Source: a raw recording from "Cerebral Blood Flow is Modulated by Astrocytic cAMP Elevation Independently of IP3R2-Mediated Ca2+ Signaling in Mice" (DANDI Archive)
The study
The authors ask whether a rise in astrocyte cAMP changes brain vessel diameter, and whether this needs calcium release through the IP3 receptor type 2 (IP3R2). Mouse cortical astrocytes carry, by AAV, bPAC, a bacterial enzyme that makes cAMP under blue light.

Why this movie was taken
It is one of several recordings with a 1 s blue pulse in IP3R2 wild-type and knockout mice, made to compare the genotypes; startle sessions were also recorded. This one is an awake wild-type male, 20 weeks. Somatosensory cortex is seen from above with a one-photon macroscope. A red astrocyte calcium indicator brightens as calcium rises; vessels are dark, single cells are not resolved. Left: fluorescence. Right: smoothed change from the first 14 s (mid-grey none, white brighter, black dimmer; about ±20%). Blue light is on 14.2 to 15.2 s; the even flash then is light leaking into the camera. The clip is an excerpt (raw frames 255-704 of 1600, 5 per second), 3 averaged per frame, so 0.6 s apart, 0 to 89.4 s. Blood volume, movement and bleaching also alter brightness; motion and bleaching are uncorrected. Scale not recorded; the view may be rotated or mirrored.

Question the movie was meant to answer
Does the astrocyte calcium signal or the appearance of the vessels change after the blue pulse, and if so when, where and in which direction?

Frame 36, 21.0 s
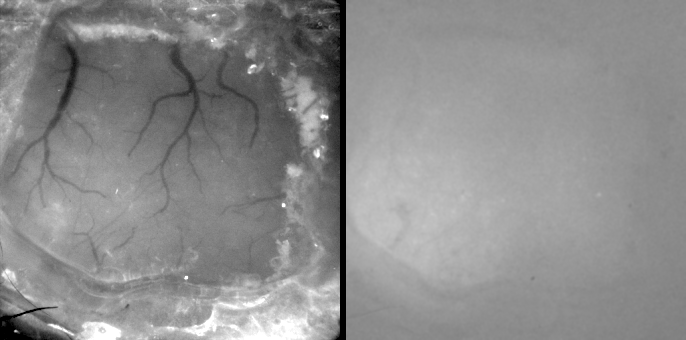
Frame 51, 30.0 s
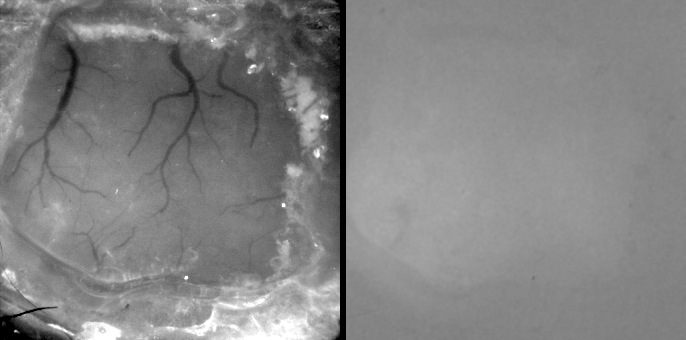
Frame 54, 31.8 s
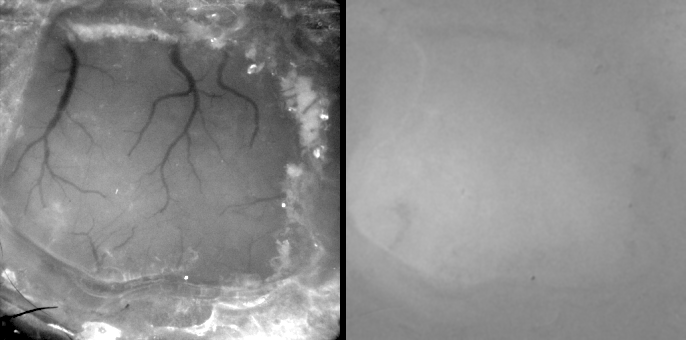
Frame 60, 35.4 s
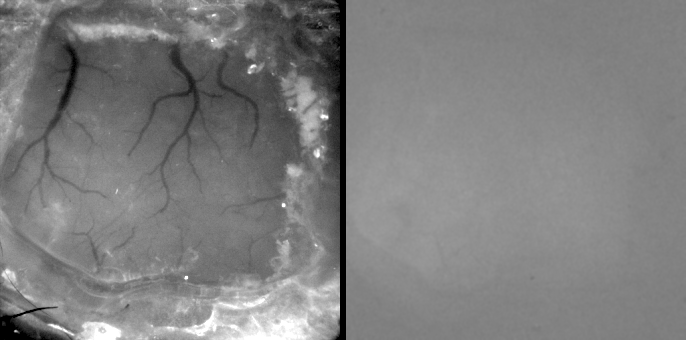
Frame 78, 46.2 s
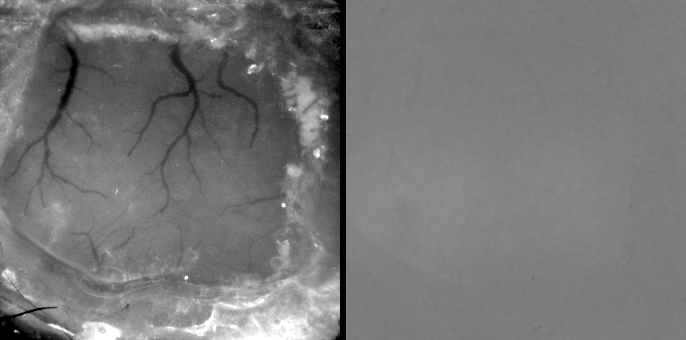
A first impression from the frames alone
Train of unlit tissue-wide rebounds confined to about 30 s after the main response. Seen: peaks near 23, 29, 32 to 33, 39 and 43 to 45 s, each about 3 to 4.5 percentage points against about 1% flicker before the pulse, all in place. The gaps are roughly 4 to 6 s and the train ends by about 46 s. Inference: the pulse may put astrocytes into a temporary excitable or oscillating state (lingering cAMP sensitising IP3R2, store refilling and re-release). Repeated arousal or slow vasomotion are rivals, as trunks lighten at several peaks. Five peaks do not prove a rhythm.

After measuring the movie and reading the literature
Brain glia flicker repeatedly after one light pulse
After one second of blue light, the glow reporting calcium in mouse brain astrocytes flared up again five times in about 30 seconds; in all four recordings from normal mice the biggest later flare came with a small body movement, so bursts of arousal may trigger at least some of them.

What cannot be tested comes first: there is no pupil, running, noradrenaline or haemoglobin record, no bPAC-free light control, and only one knockout mouse. Cause and mechanism are therefore open.

What is seen: a one-second pulse that makes astrocytes produce cAMP brightened the calcium indicator, and during the decay the signal rose again at 23.4, 28.8, 32.4, 38.4 and 42.6 s. All five rebounds (2.7 to 4.8 points) exceed the largest event before the pulse (1.3) or after 60 s (1.5), and a smooth decay cannot produce them. The train tapers, with a smaller event at 51 s. It is not a rhythm: smoothed noise is as regular in 39% of trials.

In this movie the rebounds resemble calcium. They keep the gradient of the first response and over-represent vessels no more than it did, unlike fluctuations before and later. Bone follows at a quarter of the amplitude, unlike the light leak. That argument holds in 080 for the gradient, but not in 069 or 077, where the vessel share is as before the pulse.

No other recording shows five rebounds. Three of three other wild-type pulse recordings have one or two later peaks above their own background; the one knockout has none, nor is there any so large in this mouse's startle session. The knockout keeps its first response of about 9%.

Movement counts against a purely astrocytic cause. Tracking bone landmarks, the largest rebound coincides with a movement bout in four of four wild-type recordings, and movement explains about half of the rebound variance here, above chance. Yet three of this movie's five rebounds, at 28.8, 38.4 and 42.6 s, have no detected movement. The largest bout response in the train exceeded every later one in four of four wild-type recordings: 4.8 against 1.4 points here, but only 3.2 against 2.9 in 069. That comparison is post hoc.

My reading is that arousal or movement triggers at least some surges and that astrocytes answer more strongly while still partly activated. cAMP can potentiate IP3-evoked release through IP3R2 (PMC5471599), but nothing here measures that. The knockout cannot decide, because astrocyte responses to arousal should also be reduced there (inference from established knowledge). A visible flash may itself arouse the animal (PMC10487464).

The source paper was not readable; only its record was. The nearest opened study reported no repeated calcium surges in vivo (PMC6981284). Ten searches found no report of this train, which is not proof of absence.

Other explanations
1. Movement-independent excitable state of astrocytes left by cAMP (about 25%). For: 28.8, 38.4 and 42.6 s in 074 without detected movement; confined to the decaying plateau. Against: largest event moves with the body in 4 of 4 wild-type recordings; no other recording has a five-peak train.
2. Ordinary arousal/noradrenaline responses, not enlarged (about 15%). The flash may be visible: PMC10487464 reports vascular responses in awake LED controls, attributed to seeing the light. Against: later bouts give smaller responses; startle session small (startle times not stored).
3. Vasomotion/blood volume as main cause (about 10%; contributes in all). For: in 069 and 077 vessel/tissue slope of the train (1.05, 1.30) is like the pre-pulse one (1.04, 1.34), not the first response (0.85, 0.79). Against in 074: 0.91 vs 0.85 and 1.24.
4. Movement or focus artefact (about 5%): in 074 shifts of about 0.02 px are small; after removing shift and speed, SD 1.11 of 1.60 remains; events keep the response gradient. Axial motion is not measurable.
5. Indicator photoswitching (under 3% for rebounds): should decay monotonically; inference, not tested.
Projection, averaging, excerpt: 3-frame averaging cannot create 5 separate 2-5 s surges; aliasing of breathing would also be present before the pulse. The 10 s high-pass window favours short gaps, another reason to claim no rhythm. The excerpt gives only 14 s before the pulse, so rare spontaneous trains are not excluded.

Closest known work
PMC6981284 (passages opened), the nearest: astrocyte Ca and cAMP in mouse cortex with optogenetic noradrenergic fibre stimulation and startle. Same: cortex, optogenetics, both messengers, arousal-driven calcium. Differs: it reports no consecutive repetition of Ca surges in vivo, and cAMP was not driven directly in astrocytes. Left as new: repeated unlit surges after a direct astrocyte cAMP pulse, seen as a train in one movie, and possible enlargement of movement-linked surges.
PMC10487464 (passages opened): astrocyte Opto-alpha1AR; awake vascular responses similar in LED controls. Supports the arousal rival.
PMC5471599 (opened, little shown; abstract): review; PKA potentiates IP3-evoked release through IP3R1 and IP3R2. Candidate mechanism only.
PMC12554215 (passages opened): DdPAC in cortical astrocytes; LTP persists without IP3R2. No calcium train in passages read.
PMC10089924 (passages opened): arousal-linked astrocyte calcium; no cAMP pulse.
PMC12440239 (passages opened): ChR2 astrocytes, responses to repeated light, not unlit repeats.
PMC13355343 (passages opened): noradrenergic Ca/cAMP crosstalk, olfactory bulb slices.

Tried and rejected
Regular rhythm: rejected. Time-locking between recordings: r 0.06, p 0.27. Spread: zero lag at 0.6 s sampling. My earlier dismissal of movement from whole-image shifts was wrong: bone landmarks show association beyond shifted nulls in 074 (R2 0.52, null 0.31), 080 (0.74, 0.29) and the knockout (0.32, 0.26), not in 069 (0.41, 0.53) or 077 (0.38, 0.49).
General spatial match to the first response: not kept for all mice. LL/top slope, train vs pre and first: 080 1.42 vs 0.96 and 1.68 supports it; 069 1.18 vs 1.25 and 1.52, and 077 1.22 vs 0.89 and 2.78, do not or barely. The 069 map correlation was equal before and in the train (0.92), and the knockout's was 0.97 without a train. In 080 the vessel/tissue slope does not discriminate (1.04-1.10 in all windows).
Later unresponsiveness of the field (negative pattern slopes): lead only, not kept.
Knockout 21-46 s window: contaminated by the fall of its main response; equal later windows used.

